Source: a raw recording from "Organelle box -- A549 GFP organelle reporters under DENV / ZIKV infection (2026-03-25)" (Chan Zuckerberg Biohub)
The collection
Live A549 human lung adenocarcinoma cells, each well carrying one GFP-tagged organelle marker (NPM1, H2BC21, ACTB, SLC3A2 or G3BP1), were imaged in 3D on a spinning-disk confocal in two uninfected wells, a Dengue-virus well and a Zika-virus well. It records organelles and cell appearance over time with and without virus.

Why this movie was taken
It is one of nine NPM1 fields from the Zika-virus well, D1; fields of one well may overlap and are not independent replicates. Nobody chose it for what it shows. Left: GFP-tagged NPM1, a nucleolus marker, as a maximum projection that may not span the full cell depth (gamma 0.7; brightest parts can saturate). Right: label-free phase of the same field, one plane, reconstructed from brightfield. 0.353 µm per pixel. Only 4 frames, at 0, 6, 12 and 18 h after the first; filming began a few hours after virus was added, dose not given. No channel reports which cells are infected. Cells can move, divide or detach unseen between frames. Bleaching, drift and focus are uncorrected. Contrast is fixed across the companion movies, which include uninfected and Dengue wells.

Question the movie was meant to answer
Do the NPM1 signal, the nuclei or the cells' number and shape change over 18 h in the Zika-virus well, and if so, how?

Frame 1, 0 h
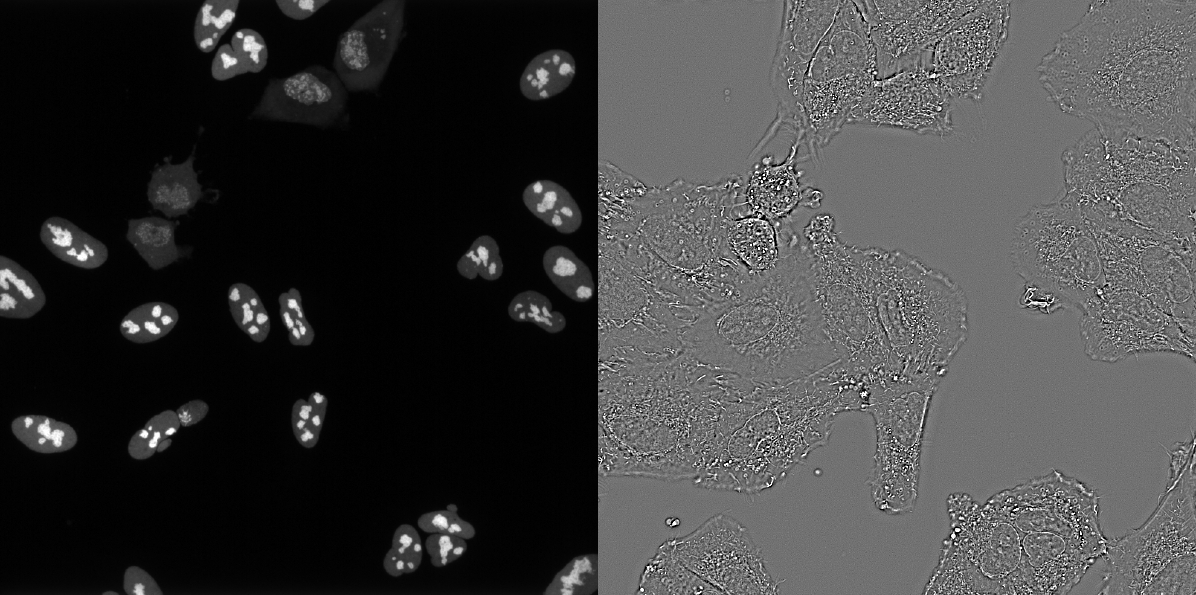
These A549 lung carcinoma cells carry GFP-tagged NPM1, a chaperone that shuttles between nucleus and cytoplasm and concentrates in the nucleolus's granular component, where ribosomal subunits are assembled. In most cells it fills several bright, irregular nucleoli above a weaker nucleoplasmic pool and is nearly absent from the cytoplasm, as expected of interphase cells making ribosomes. Some nuclei are lobed, and one is flanked by a smaller nucleus with its own nucleolar material and a tiny micronucleus-like body, probably from earlier faulty segregation in this cancer line.

Two adjacent pairs differ: NPM1 spreads through their cytoplasm and forms only fine grains in the nuclear region. Nucleoli dissolve in mitosis and rebuild from small prenucleolar bodies, so these are probably sisters leaving division. The upper pair is already spread; the other is compact and blebbing, so stress or early death remains possible there.

Zika virus replicates on ER membranes, but some flavivirus capsid proteins also enter nucleoli, and the infection can kill A549 cells. The experiment asks whether nucleoli, nuclei or cell survival change. A few hours after virus addition, most cells are flat, in islands separated by bare substrate, without obvious widespread damage; which are infected is unknown.

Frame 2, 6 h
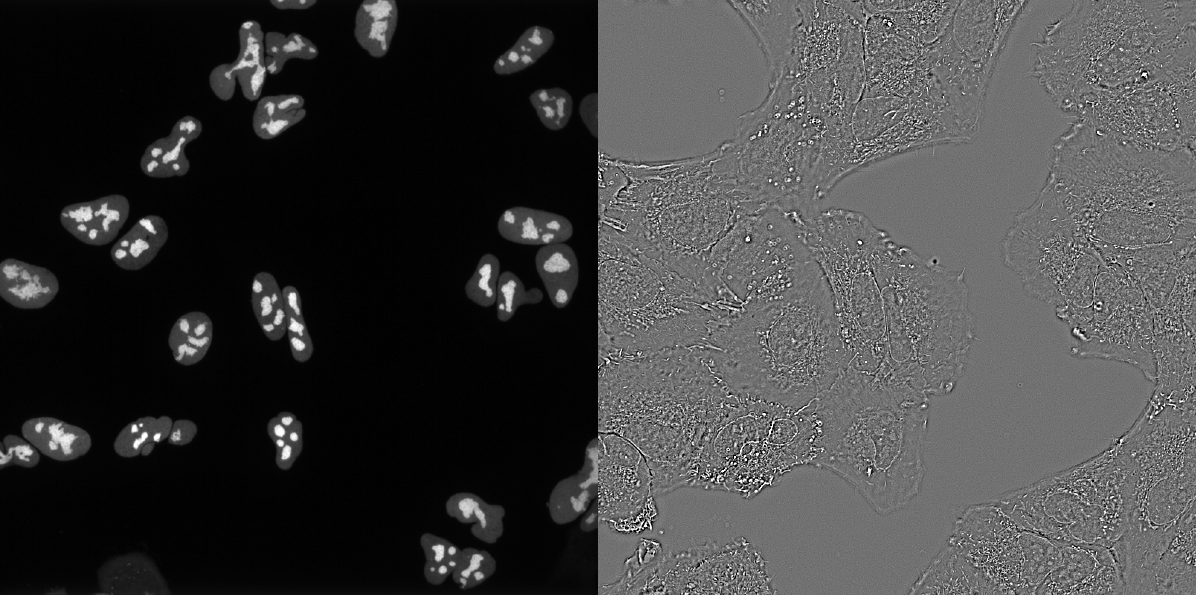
The dividing cells appear to have finished and rebuilt their nucleoli. Neither dim pair remains, and nearby nuclei now hold large NPM1 bodies with almost no cytoplasmic signal. Six hours is ample for prenucleolar material to fuse around active rDNA as NPM1 returns to the nucleus; a similar pair in an uninfected well also resolves within one such gap, though matching cells is tentative. Flat, attached cells where the blebbing pair sat favour late division over death. Nuclei near the upper pair's former place are deeply lobed or cleft, and some post-division nuclei in that uninfected well are lobed too, so this shape alone does not point to virus.

Elsewhere nucleoli persist. One nucleus in the central island keeps the same five separate, compact nucleoli it had at 0 h, slightly rounder, so nothing suggests a shutdown of rRNA transcription there. One nucleus at the left edge has dimmer, more ragged nucleoli and a slightly brighter nucleoplasm, as if NPM1 were leaving the nucleolus, perhaps before mitosis. The nucleus with its small companions is still intact. A dim, diffuse cell at the lower edge may be a new mitosis.

The islands have spread and become more continuous, without widespread rounding or loss: no clear Zika damage yet.

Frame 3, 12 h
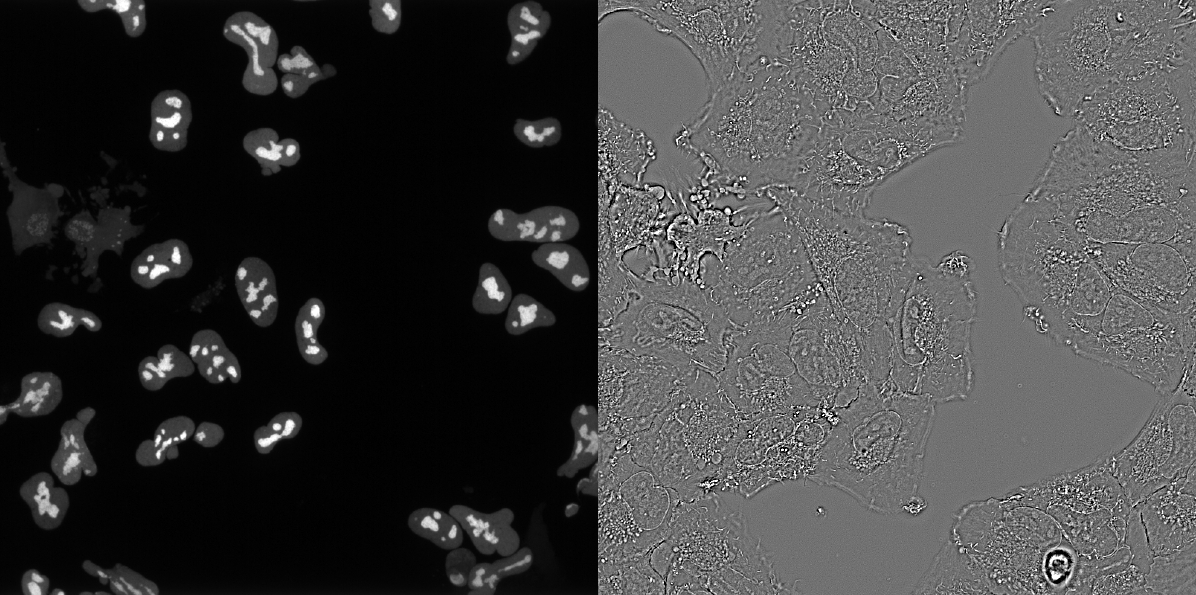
Another pair of cells, at the left edge, appears to be leaving mitosis. NPM1 is spread through their cytoplasm and collects as fine grains in two nuclear regions, as when prenucleolar bodies form on reforming chromatin. Their ragged, blebby margins fit daughters respreading, and similar ragged pairs occur in uninfected wells, so no viral stress need be invoked. The mother may be the nearby cell with ragged nucleoli at 6 h. At the lower edge, the dim cell has given way to nuclei with nucleoli, consistent with completed division.

In the central nucleus the five compact nucleoli have become one long body and one small one, with little change in total nucleolar area. That is what coalescence of liquid-like granular component would produce, if it is the same cell. Several nuclei look more indented than at 6 h. Uninfected nuclei under similar crowding stay smoother, so crowding alone is a weak explanation, but a second field of this Zika well has not changed yet, so attribution to virus would be premature.

A small, round, refractile body in the lower-right island, about 10 µm across, holds diffuse NPM1 with one bright cap. It is smaller than the dividing cells and is probably a dying one. Elsewhere cells remain attached, so widespread Zika killing is still not evident.

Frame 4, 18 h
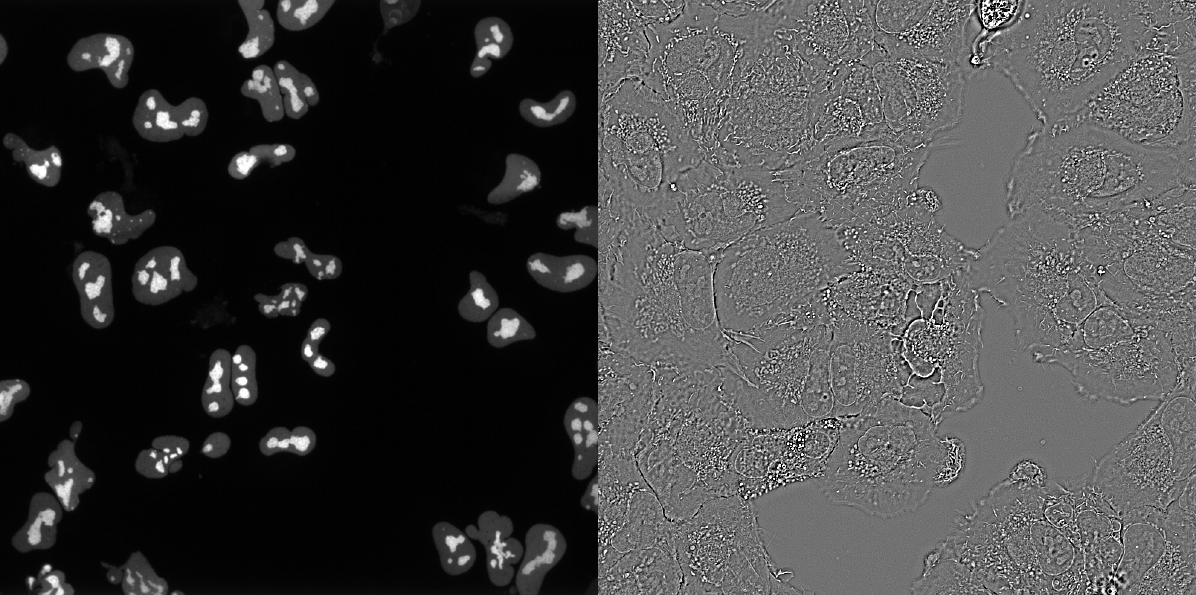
Nuclear bending is now the main change. Many nuclei across the field are bean-shaped, hooked or lobed, and about four in ten are strongly indented, although their NPM1 remains nuclear and nucleolar. Many hollows face a patch of densely granular cytoplasm beside the nucleus, as if packed organelles pressed into it. Elsewhere, Zika gathers ER into perinuclear replication compartments of 50–300 µm² from about 16 h after infection [PMC10754076], so such a mass is a plausible cause; ER is not labelled here. A second field of this well bends too, whereas uninfected fields, some just as crowded, stay mostly smooth, so crowding alone is unlikely. In the central island a curved nucleus lies just inside a sharp border in phase, its hollow filled with granules and smooth pockets beside it, from vacuoles or retracting edges.

The pair leaving mitosis at 12 h has probably rebuilt its nucleoli: its cytoplasmic NPM1 is gone, and two nuclei nearby carry large nucleoli plus small dots, perhaps unfused prenucleolar bodies. Two small, irregular nuclei near the central island may also be new sisters.

The lower-right refractile body has left its place, but a refractile clump lies close by at the field edge, perhaps its remains. A new rounded cell at the upper edge has cytoplasmic NPM1 with ring- or crescent-shaped bodies and a retraction tail, which favours injury over mid-mitosis. Most cells stay spread, so widespread killing is still not evident.

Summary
NPM1 condenses with ribosomal RNA and proteins in the nucleolus's granular component, so its pattern follows ribosome production and the cell cycle. In these A549 cells it stays mainly in bright nucleoli above a weaker nucleoplasmic pool throughout. The clear exceptions are probably cells at division. At 0 h two pairs, and at 12 h another at the left edge, have NPM1 through their cytoplasm and only fine nuclear grains, as prenucleolar bodies reform around new nuclei. By 6 h and 18 h respectively, nearby nuclei carry large nucleoli and the cytoplasmic signal is gone, so rebuilding takes less than about six hours if the matches are right; uninfected wells contain similar pairs. Interphase nucleoli also merge: one central nucleus goes from five compact bodies at 0 and 6 h to two at 12 h and one at 18 h. The main lasting change is in the nuclei, which become slightly more indented by 12 h and widely bent or lobed by 18 h, often around granular cytoplasm. Meanwhile the cells spread and their islands come closer together. A refractile body at 12 h and a rounded cell at 18 h are probably dying or injured.

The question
The movie answers partly. NPM1 shows no lasting, field-wide loss from nucleoli or leakage into the cytoplasm: nucleoli fill about a fifth of the nuclear area in every frame, with steady brightness, as in uninfected wells. The dispersal at 0 and 12 h is best explained by mitosis. Nuclear shape does change. Strongly indented nuclei rise from 1 of 17 measured at 0 h to 12 of 28 at 18 h. A second field of the same well reaches 12 of 33, while four fields from two uninfected wells total 4 of 78 at 18 h, some of them nearly confluent. Crowding alone is therefore an unlikely cause, and a Zika effect is the better reading. It is not proven: infected cells are unmarked, only one Zika well is sampled, and its fields are not independent. By eye, nuclei rise from about 25 to the mid-30s, through division, immigration or both; uninfected fields also mostly gain nuclei. Cells remain mostly flat as bare substrate shrinks. Widespread killing is not visible, though six-hour gaps could hide detachment. In other work, Zika-infected A549 cells begin rounding around 24 h after infection [PMC9431523], so the movie may end just before it.

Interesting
1. Many bent nuclei at 18 h are hollow toward a densely granular patch of cytoplasm. Zika gathers ER beside the nucleus elsewhere [PMC10754076], and such a mass could press it in; altered cytoskeletal tension is an alternative. Confidence is high for the bending, low for the cause. Test with an ER marker, viral dsRNA or NS3 staining, and lamin imaging.

2. A small companion nucleus beside one lobed nucleus, about 70 µm² in area, keeps NPM1 and brighter nucleolar material in all four frames. It probably retains an import-competent envelope and perhaps rDNA. Persistence is fairly certain; rDNA content is a guess. Test with rDNA FISH, lamin B1 staining and nascent-RNA labelling.

3. As the central nucleus's nucleoli merge, their total area stays near 50 µm², which favours ordinary fusion over a dip in RNA polymerase I activity. Confidence is moderate, since identity is inferred. Test with minute-scale imaging and 5-ethynyluridine labelling.

4. Faint, grainy NPM1 patches without an obvious nucleus lie near the central island at 12 and 18 h, and near the former dividing pair and the right-hand island at 18 h. They may be fragments shed by blebbing cells or remnants of dying ones. Confidence is low. Test with full z-stacks, a membrane dye and a caspase reporter.

